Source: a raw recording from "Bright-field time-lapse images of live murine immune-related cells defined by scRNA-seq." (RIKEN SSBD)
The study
Single live mouse cells were filmed, then isolated by an automated cell picker and profiled by single-cell RNA sequencing, which gave each cell its type. One set covers three cell lines (T cell, leukemia, hematopoietic progenitor); the other covers primary blood CD4+ T, CD8+ T and B cells.

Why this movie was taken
It is one of many recordings pairing a cell's bright-field appearance with its sequenced type, and was not chosen for any event. The cell followed was typed as the leukemia line; the three lines were apparently imaged as a mixture (inferred from the file name). Greyscale transmitted light, Nikon Ti2-E inverted microscope, 20x objective, one focal plane; brightness is optical contrast and depends on focus, not a reporter. There are 30 frames, 1 min apart, 0 to 29 min. The single panel is a 32 x 32 µm crop, enlarged 4x from 100 x 100 px (0.08 µm per pixel as shown), so fine detail is limited; contrast is fixed. The crop appears re-centred on the cell in each frame, so travel cannot be read and neighbours or debris may shift; any other cell is of unknown type. No treatment or stimulus is recorded; medium, temperature and substrate are unknown.

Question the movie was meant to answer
What do the outline, size and internal texture of this cell look like over 29 min, and do they change?

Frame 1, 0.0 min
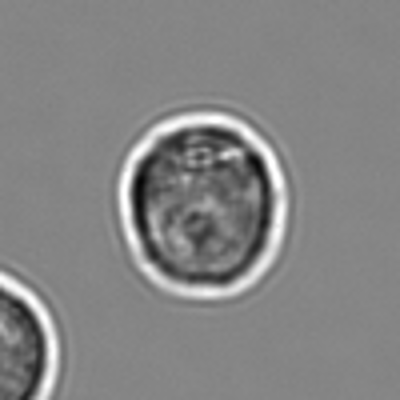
The cell being followed is a mouse leukemia-line cell, a blood-lineage cell that grows in suspension and has no need to spread on a surface. In such cells an actomyosin cortex under the membrane holds a rounded shape against internal pressure. A large nucleus usually fills most of the volume, with mitochondria, Golgi and vesicles packed into the remaining cytoplasm. With no stimulus recorded, the movie probes baseline behaviour: whether the cortex, nucleus and organelles hold steady or rearrange over half an hour, in a cell whose identity is known from its RNA.

At the start the cell looks intact and unspread. It is a slightly elongated oval, about 13.5 by 15 µm to the outside of its bright rim and 11.5 by 12.5–13 µm to the rim's inner side, with a continuous smooth edge and no blebs, protrusion or cleavage furrow. Its contents are uneven: small, highly refractile bodies cluster at one end, probably vesicles or lipid droplets in a pocket of cytoplasm. The broader, mottled region towards the opposite end is probably the nucleus, and the dark patch within it could be a nucleolus, although a single focal plane cannot settle this. That off-centre layout suggests an interphase cell with its organelles gathered to one side of the nucleus. A neighbour of unknown type lies about 8 µm away.

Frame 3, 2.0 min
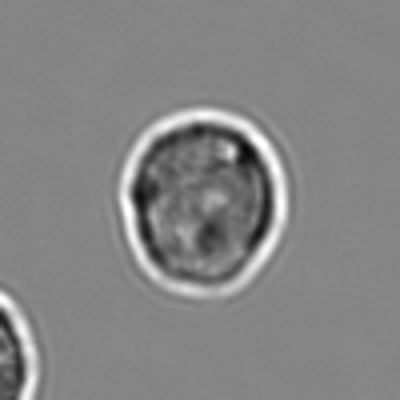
The cell keeps its volume and rounded form, as far as its profile shows, but its cortex and contents are not still. The outline shifts gently from minute to minute: one flank flattens at 1 min, and by 2 min the opposite side of the narrower end has flattened while a shallow dent marks the first flank. No bleb, protrusion or furrow forms. Small, uneven changes in actomyosin tension could bend a soft, unattached cell this much, though a slight roll could also change its profile. The gap to the neighbour widens from about 8 to 10 µm, so at least one of the two cells is moving or drifting.

Inside, most of the rearrangement comes in the first minute. The refractile cluster is reduced to one clear body near the edge, which shifts about 0.7 µm, while the dark patch, the possible nucleolus, shifts more than 1 µm the opposite way on the other side of the cell's centre and loses its ring-like look. A small in-plane turn would move both in these directions, but not the patch as far, since it lies nearer the centre. Out-of-plane rolling, organelle movement or a focus change must add to it, so lost bodies need not mean lost vesicles.

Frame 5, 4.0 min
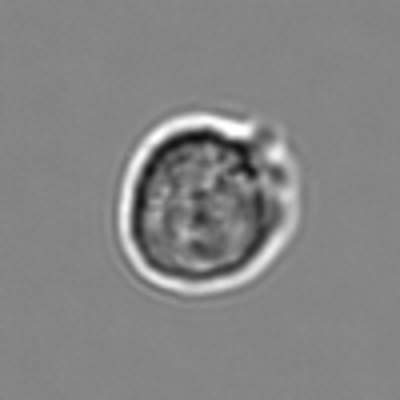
The cell breaks its rounded symmetry and pushes out a protrusion on one flank, probably where the cortex has loosened or actin is assembling against the membrane. At 3 min the body is rounder, the earlier dent has gone, and only a faint smudge lies outside that flank. By 4 min a thin, knobbly fringe about 2–3 µm deep covers it, while the opposite side stays smooth. The fringe's low contrast and uneven lumps suit a ruffling, actin-driven sheet or a cluster of small blebs better than one pressure-driven bleb, which would usually be smooth and round. Adhering debris is a weaker alternative.

The fringe forms beside the pocket that held the refractile body, which narrows at 3 min and is no longer distinct at 4 min. Those contents may be shifting with the cortex, or may simply have left focus. The dark internal patch now appears as several smaller spots, so calling it a nucleolus looks less secure. The main body shows no obvious swelling or collapse, which argues against lysis.

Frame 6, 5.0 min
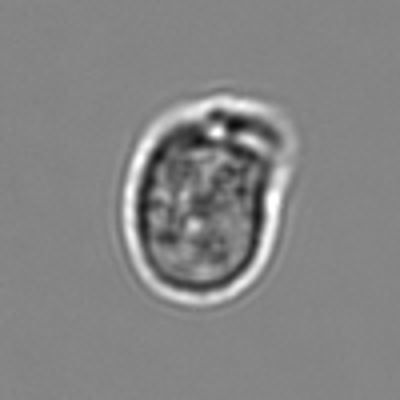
The cell reorganises its protrusion within a minute instead of withdrawing it. The lumpy fringe has gone from most of the first flank, where the edge is smooth again, and a rounded, crescent-shaped cap about 2–3 µm deep now covers the adjacent end. The body and cap together make an oval about 17 by 13.5 µm to the outer rim, roughly 2 µm longer than at the start, so the cell is clearly polarised towards one end.

The cap's outer edge runs into the cell's own outline, which weakens the debris explanation. A dark inner border still separates it from the granular body. That suits a broad bleb, with membrane lifted off an older cortex by internal pressure, so I now give blebbing more weight than at 4 min; a folded, actin-driven ruffle remains possible. The shift may reflect retraction on one side and new growth on the other, or the cell rolling, since the internal spots also changed. The refractile dot at the cap's base could be a vesicle or a membrane fold.

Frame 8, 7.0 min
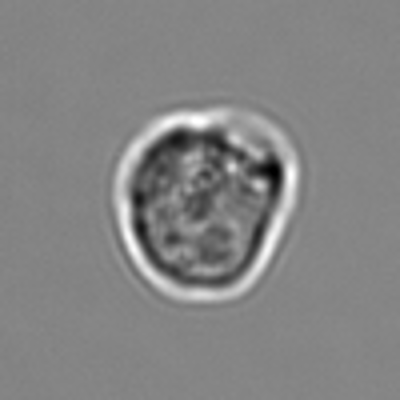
The cell keeps its polarity towards the same end while remodelling the protrusion there. At 6 min granular cytoplasm reaches the outer edge over part of the former cap, and the remaining clear part forms an angular shoulder. By 7 min that shoulder has rounded into a smooth, organelle-poor cap, still about 2 µm deep, bounded by a notch on one side and a dark patch on the other. The body has shortened and widened, tapering away from the cap.

A single bleb usually fills and retracts within a minute or two in other cells, so a clear cap present in three successive frames more likely reflects renewed blebbing or an actin-rich protrusion that excludes organelles. Cytoplasm may be flowing into the older part as cortical tension changes, though rolling could contribute.

Two broad, dark patches in the body persist from 6 to 7 min, making them plausible nucleoli or dense nuclear regions. The edge stays continuous, arguing against lysis.

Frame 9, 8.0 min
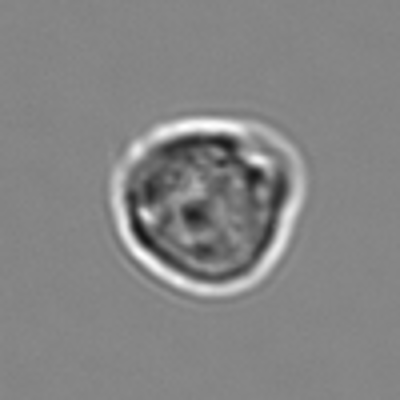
The cell shifts its clear cap a little further round its edge while the body keeps changing shape. The side of the cap that was notched at 7 min is now smooth, with a continuous dark border beneath it. The clear zone, narrower but still about 2 µm deep, lies nearer the adjacent flank, where a pale strip separates the dark inner border from the outer edge. Membrane probably settles back onto a contractile cortex on one side while it lifts, or actin extends, on the other. Blebs travel round the edge this way in some other rounded cells, but a slight turn of the whole cell would also fit, since the lower internal patch shifts in the same rotational sense.

The cell is now slightly wider than long. The central patch stays near its earlier position and looks darker and more compact, while the lower one fades, so only the first gains support as a nucleolus. A refractile body appears near the opposite flank, possibly a vesicle entering focus.

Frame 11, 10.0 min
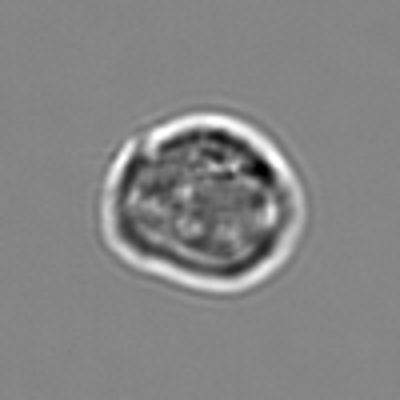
The cell draws in the main part of its clear cap within a minute, while a smaller remnant appears further round the edge. By 9 min the former cap site is smooth, with the dark inner border close beneath the outer edge, and the outline is rounder. This suits membrane being pulled back onto a contractile cortex. Just beyond it, in the direction the cap was already shifting, the inner border is interrupted and the rim is dim. By 10 min that stretch is a shallow clear strip with a refractile body at its base, so the loosened zone has probably travelled on in a weaker form instead of closing altogether.

A small nick at the narrow end at 9 min is gone by 10 min. The flank opposite the former cap now bulges as a broad, shallow lobe, set off by a sharp notch on one side and a slight dent on the other. The active sites now lie on two sides, so the cell probably has weak, shifting cortical tension rather than one fixed front, although rolling could bring folds into profile.

The central dark patch shrinks at 9 min and is lost among mottling by 10 min, so the support I gave it as a nucleolus at 8 min no longer holds. Refractile and dark bodies emerge beneath the former cap side, possibly vesicles gathering or entering focus.

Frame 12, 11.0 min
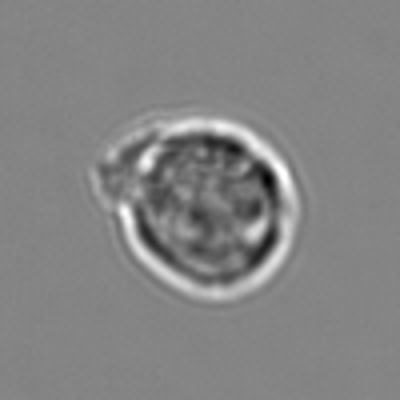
The cell concentrates its deformation into one protrusion, which replaces the broad lobe seen at 10 min. Over the upper part of that flank, next to the notch, a wedge about 3 µm deep on a base about 7–8 µm wide now projects, while the rest of the lobe has drawn in and the body is rounder. Its edge is faint and angular and its interior grey and uneven, much like the 4 min fringe. That suits a thin, actin-rich ruffle better than a smooth bleb, although pressure could have started the bulge. The bright rim is interrupted at the base, and a refractile streak lies near the old notch, probably a membrane fold or remnant of the former edge.

On the opposite side, a dark patch and a pale crescent both shift about 1 µm in the same rotational sense, so a slight turn may contribute. The bodies clustered beneath the former cap side have mostly faded, which weakens the idea of gathering vesicles and favours a focus change.

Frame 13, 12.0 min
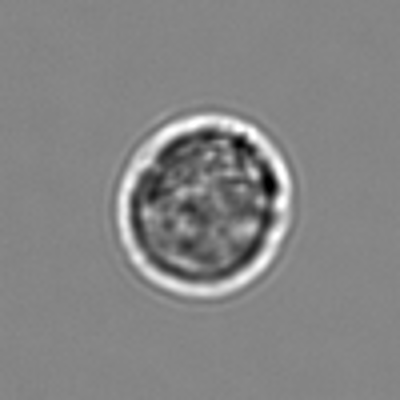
The cell withdraws the wedge completely within a minute and returns to a compact, slightly oval outline of about 13.5 by 14.5 µm, close to its starting size. A continuous bright rim now crosses the wedge's former base, and the refractile streak there has gone, leaving only a slight inward kink in the inner border. This suits a contractile cortex pulling surplus membrane back in, as when most of the cap was drawn in by 9 min, and such rapid reversal argues against a stable leading edge. Two dark central patches and a pale streak near the margin keep roughly the same arrangement, so a large roll hiding the wedge is unlikely.

The side away from the wedge stays uneven: very dark spots line its edge, a small notch interrupts the rim, and fine refractile bodies lie beneath. These could be folded cortex and vesicles, but similar bodies faded at 11 min, so sharper focus there may contribute. The intact edge and textured interior again suggest a living, actively contracting cell rather than lysis.

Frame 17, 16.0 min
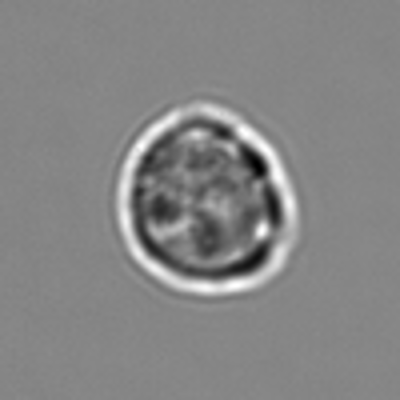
The cell starts another, weaker cycle of protrusion and withdrawal, reusing the wedge's flank before shifting activity to the other side. At 13 min that flank flattens, and a nick interrupts the edge beyond it. By 14 min the flank swells outward by less than 1 µm over a pale pocket, whose dark inner border lies 2–3 µm inside the rim. By 15 min the swelling has drawn in and the body's texture is fairly even. This suits membrane or weak cortex giving way slightly and then being pulled back by actomyosin, though an inward fold of the cortex could also enclose the pocket. Activity at the wedge's site hints at a persistent weak spot, and makes pressure a likelier contributor to that wedge than I allowed. However, the internal pattern changes almost completely between 14 and 15 min, so a roll or focus change may have helped hide the pocket.

By 16 min the cell tapers at one end, with a straight flank leading to a shallow bulge near the notch seen at 12 min. The rim dims there, beside a refractile dot, possibly a membrane fold or vesicle.

Two broad dark patches stand out at 16 min but not at 15 min, so focus or rolling remains as plausible as nucleoli coming into view.

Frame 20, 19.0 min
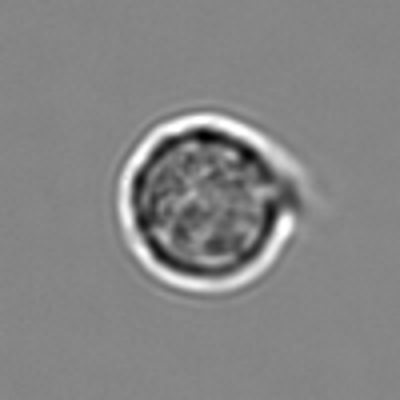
The cell keeps cycling between protrusion and withdrawal, and by 19 min concentrates activity at one site on the flank that bulged at 16 min. At 17 min that bulge broadens, with two refractile bodies beneath it, while the tapered end flattens. At 18 min the end pushes out again as a blunt lobe with a sharp shoulder, probably pressure-driven where the cortex yields.

By 19 min the lobe has drawn in and the body is nearly circular, but a thin, faint, pointed flap extends about 3 µm from a gap in the rim on the bulging flank. Its shape suits an actin-rich ruffle or membrane fold better than a rounded bleb; a trailing or tethered remnant is possible. It points roughly opposite to the 11 min wedge, which would mean more than one permissive site if the cell has kept its orientation. That is uncertain, because the internal pattern does not carry over from 18 to 19 min.

The refractile bodies are no longer distinct, leaving a pale streak at the flap's base. The two dark patches persist to 17 min, fade at 18 min, and only smaller spots are clear at 19 min, so their identity remains unsettled, and rolling or a focus shift is a likely part of the change.

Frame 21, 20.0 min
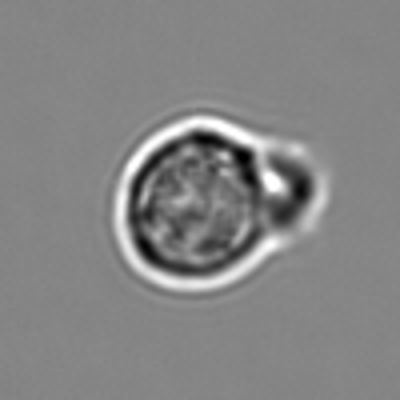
The cell pushes out its largest protrusion so far, from the same gap in the rim where the thin flap stood at 19 min. Within a minute the flap is replaced by a broad lobe about 4–5 µm deep and 7–8 µm wide, while the granular body narrows slightly along that axis, as if some cytoplasm is being squeezed outward.

A dark border still crosses much of the lobe's base, and the lobe lacks the body's fine granularity. That suits membrane lifted off an older cortex by internal pressure, so the 19 min flap may have been an early or edge-on stage of this protrusion rather than a separate ruffle. The lobe's faint, angular outer edge still leaves room for actin assembly or folding. A very refractile body just outside the base could be a vesicle, a fold or a lens effect of the curved neck.

Inside, the lower dark patch and a refractile body near the lobe's base keep roughly their places, so a large roll is unlikely. The smooth remaining edge argues against lysis.

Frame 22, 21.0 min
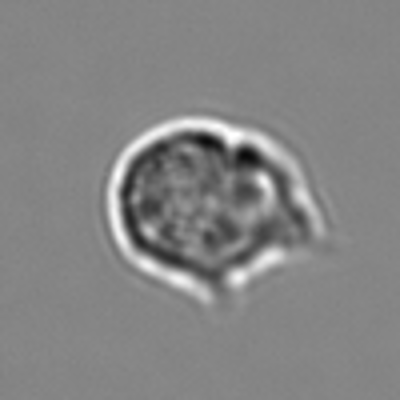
The cell now seems to fill its large lobe with cytoplasm instead of pulling it back. The dark border across the lobe's base is gone and granular contents reach further towards the lobe, while overall length stays near 17 µm. This suits an older cortex that has broken down or opened, letting pressure and contraction drive cytoplasm outward. A sharp cleft on one side probably marks the remaining neck. It has no matching cleft opposite, so a cleavage furrow is unlikely.

The cell also draws out two faint points, one at the lobe's end and one on the adjacent flank, with the rim interrupted at each and a slightly concave edge between them. Thin actin-rich folds or local tethering under tension would fit better than round blebs, though neither can be confirmed.

The refractile body outside the old base is replaced by a pale crescent beside a dark round patch, perhaps a displaced organelle or fold. The internal pattern has changed enough that some rolling may contribute.

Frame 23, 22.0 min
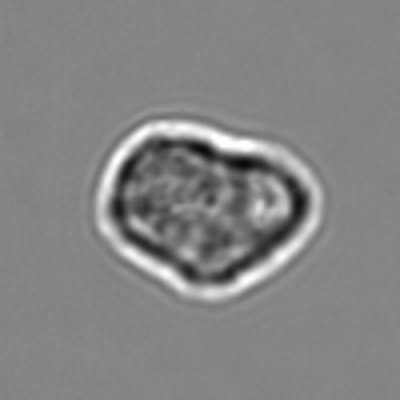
The cell keeps its large lobe and makes it part of the main body, while drawing in the two faint points. Both gaps in the rim have closed, the lobe's end is now smooth and round, and the concave edge between the points has straightened, leaving only a blunt corner on the flank. This suits a contractile cortex re-forming under the lobe's membrane and pulling in thin folds. A slight focus change may exaggerate it, since the dark border looks thicker around much of the cell.

The sharp cleft has opened into a shallow saddle, further weakening the case for a cleavage furrow. Length stays near 17–18 µm, so the lobe has neither clearly grown nor retracted. Where the pale crescent was, several small refractile bodies now sit inside the lobe, probably vesicles or other organelles in cytoplasm that has entered it. A pale streak and dark patch at the opposite end keep their places, so a large roll is unlikely over this minute.

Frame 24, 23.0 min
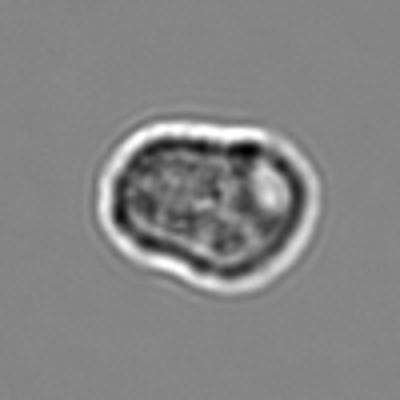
The cell absorbs its large lobe further into a broad, rounded body, even though the lobe has now lasted about three minutes. The saddle at its old neck has almost levelled, the lobe's shoulder has widened, and the blunt corner on the flank has become a smooth curve, while length stays near 17–18 µm. A re-formed cortex is probably evening out its tension here as cytoplasm spreads sideways. On the opposite flank, away from the lobe, a straight stretch has become a shallow dent. The two slight indentations are offset and the neck is widening, so this still does not look like a cleavage furrow.

Inside the lobe, the small refractile bodies give way to one smooth, pale oval about 2–3 by 4 µm. It could be organelle-poor cytoplasm, a vacuole, or a lens effect of the domed lobe, so the earlier bodies were less certainly separate vesicles than I suggested at 22 min. The rest of the internal pattern carries over closely, with a small in-plane turn of roughly 10°, so a large roll is unlikely and the contents have moved with the cell more than they have rearranged.

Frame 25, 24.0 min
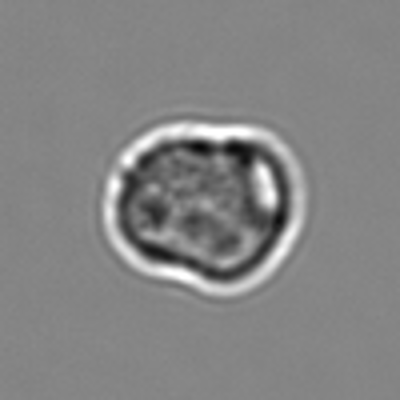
The cell begins drawing the large lobe back towards its centre, about four minutes after it appeared. Length falls from about 17.5 to 16 µm while width stays near 14 µm, and the lobe's end has flattened. This suits an actomyosin cortex, re-formed under the lobe, now contracting. The smaller profile need not mean lost volume, because the cell may have thickened out of plane.

Inside the lobe, the pale oval narrows to a bright, sharply edged streak about 1.5 by 4 µm, parallel to the membrane. Such a change makes a fixed vacuole less likely than a compressed clear pocket or a lens effect of the curved surface, though a focus shift could contribute.

The dent on the opposite flank persists and a slight kink remains at the old neck, but neither deepens into a furrow. A new small nick interrupts the rim at the end away from the lobe, perhaps a local fold or weak spot. Dark patches nearby look broader and smoother, so their identity stays open.

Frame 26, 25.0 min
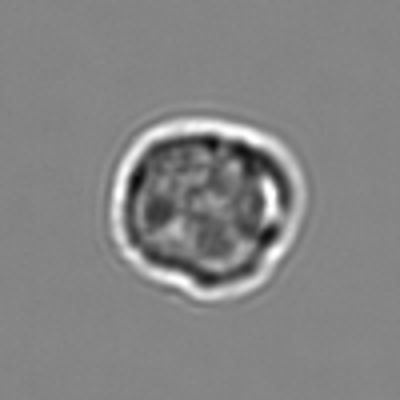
The cell continues to pull the large lobe in and becomes rounder, now about 15.5 by 14.5 µm, compared with 16 by 14 µm a minute ago. The old neck is almost level and the nick at the far end has closed, so that nick was a passing fold rather than a lasting weak spot. Both suit a contractile cortex evening out the surface.

The retraction is uneven. A new kink with a very dark spot appears at the other side of the lobe's base, leaving a shallow cap at its end, where the rim is faint. The bright streak inside narrows to about 1 µm and curves along the membrane, as a shrinking clear pocket or lens effect beneath a flattening dome would. Membrane may be buckling where cortex contracts, or lifting slightly beyond it.

The opposite flank's dent persists and sharpens, with a low bulge beside it, but nothing deepens across the cell as a furrow would. The dark patch at the far end keeps its place and looks rounder, arguing against a large roll, while the central patches blur together.

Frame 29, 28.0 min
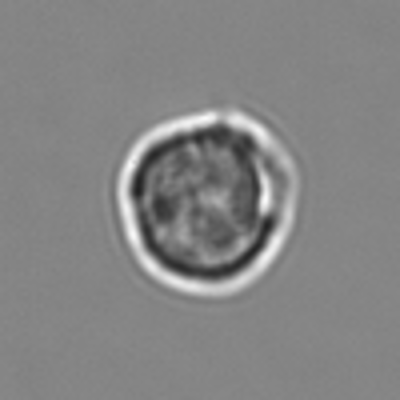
The cell finishes absorbing the large lobe's bulk and becomes nearly circular by 26 min, about 14.5 µm across, but it keeps a thin, organelle-poor crescent under the membrane at the lobe's site. The opposite flank's dent disappears in that first minute, so it was a passing cortical deformation and not an early furrow. The shape barely changes at 27 min.

By 28 min the crescent stands out as a shallow clear cap, and a small nick and a corner appear on the adjoining flank. The cap does not look newly lifted. The bright streak at its base lies about 2.5 µm inside the cell's outer edge, much as at 26–27 min, and the edge over it has not moved outward. What has changed is the dark border just under the outer rim, which has faded, while a dark border follows the streak's inner side. A cortex still being remodelled beneath the lobe's old membrane would fit, with the granular cytoplasm held back behind it, but a small focus shift could also redraw these borders. The streak breaks into two at 27 min and rejoins along the cap's base, so it more likely marks a curved interface than an organelle.

The dark patch at the far end holds its place throughout, arguing against a large roll; it could be a nucleolus or another dense region.

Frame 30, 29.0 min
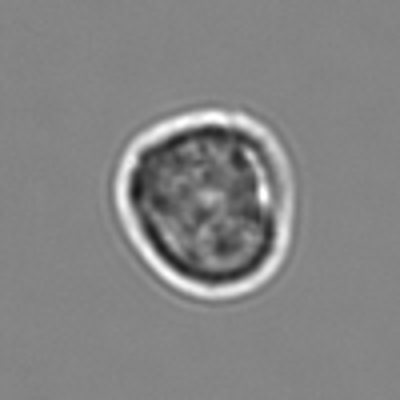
The cell smooths the clear cap further into its outline instead of enlarging it. The corner at the cap has rounded off, the nick on the adjoining flank has faded, and the clear zone is slightly thinner, with its bright streak now about 2.3 µm inside the outer edge, but it follows more of the edge. The streak is longer and thinner, and over its upper part a dark border again lies outside it, towards the membrane. This suits a cortex firming up under the lobe's old membrane and pulling it taut, although a small focus change could also redraw these borders.

The rest of the cortex still shifts: the flank diagonally opposite the cap straightens and a slight corner forms at the far end, while overall size stays near 14 by 15 µm. The far-end dark patch fades and another near the tapering end sharpens, so neither is a secure nucleolus. The central pale spot holds its place, arguing against a large roll.

The cell ends the movie rounded and intact. Its repeated, reversible protrusions indicate a restless cortex, with no visible division or lysis.

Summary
A rounded leukemia-line cell holds its shape by balancing internal pressure against a contractile actomyosin cortex. Here that balance probably fails locally and recovers repeatedly. The cell starts as a smooth oval, then pushes out a lumpy fringe at 4 min and a clear, organelle-poor cap that shifts along the edge from 5 to 8 min. Most of the cap is drawn in by 9 min, though a weaker remnant lies further round at 9–10 min. A lobe and then a wedge form on the opposite flank at 10–11 min and are gone by 12 min; a slight swelling of less than 1 µm comes and goes there at 14–15 min. Activity then returns towards the former cap side. A thin flap at 19 min gives way at 20 min to the largest lobe, 4–5 µm deep. Cytoplasm seems to enter it at 21–22 min, and the cell absorbs its bulk by 26 min, keeping a thin clear crescent beneath the membrane there to the end. Pressure-driven blebbing suits the smooth caps and lobes best, with actin ruffling possible for the thin, angular protrusions. Blebs grow within tens of seconds in other cells (PMC9337749), too fast for 1 min frames to catch, and neither actin nor myosin was imaged.

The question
The movie answers partly. The outline clearly changes: smooth oval at 0 min, elongated and capped at 5–6 min, wider than long at 8 min, tapered at 16 min, lobed at 23 min, rounded at 26–29 min. Measured to the outer rim, the profile is about 13.5 by 15 µm at the start and 14 by 15 µm at the end, reaching about 17.5 by 13 µm at 6 min and 17.5 by 14 µm at 23 min. The cell therefore shows no clear lasting size change, although one plane cannot give volume. The texture stays granular but its pattern changes, and nucleus, nucleoli and vesicles cannot be separated from focus change or rolling. One cell cannot show whether this behaviour typifies the line. Three other leukemia-line recordings from the dataset also show constant reshaping, but with more elongated profiles and tails or ruffles, and a T-line cell also forms lobes, so a restless edge alone does not identify the type.

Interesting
1. Protrusions favour one side of the image: at 5–8, 16, 19–24 and, as a clear crescent, to 29 min, with the opposite flank active at 10–11 and 14 min. This could mark a lasting weak cortex or early polarity. From 21 min the internal pattern can be followed, so the lobe and crescent do share a site. Confidence is low for the whole movie, because that pattern is lost between 14 and 15, 18 and 19, and 20 and 21 min, when the cell may have turned. Imaging labelled actin, myosin and ezrin in 3D, with a nuclear marker for orientation, would test it.

2. The fringe, wedge and flap vanish or change form within a minute, and the clear cap lasts about four, but the large lobe takes about six minutes to be absorbed, against 1–2 min for bleb retraction in other cells (PMC4632591). Its dark basal border is lost at 21 min, so old cortex may break down while a new one forms outside it, as proposed for blebs in Dictyostelium (PMC12699424). The timing is fairly secure, the mechanism is not. Faster imaging of membrane and actin, with and without myosin inhibition, would test it.

3. Clear zones lack granules, and from 24 to 29 min a bright streak stays 2.3–2.8 µm inside the edge of the old lobe, even as the lobe flattens. An old or inner cortical layer might hold organelles back, or the streak may be a curved-interface lens effect. Confidence is low. Focus stacks with organelle and cortex labels would distinguish these.

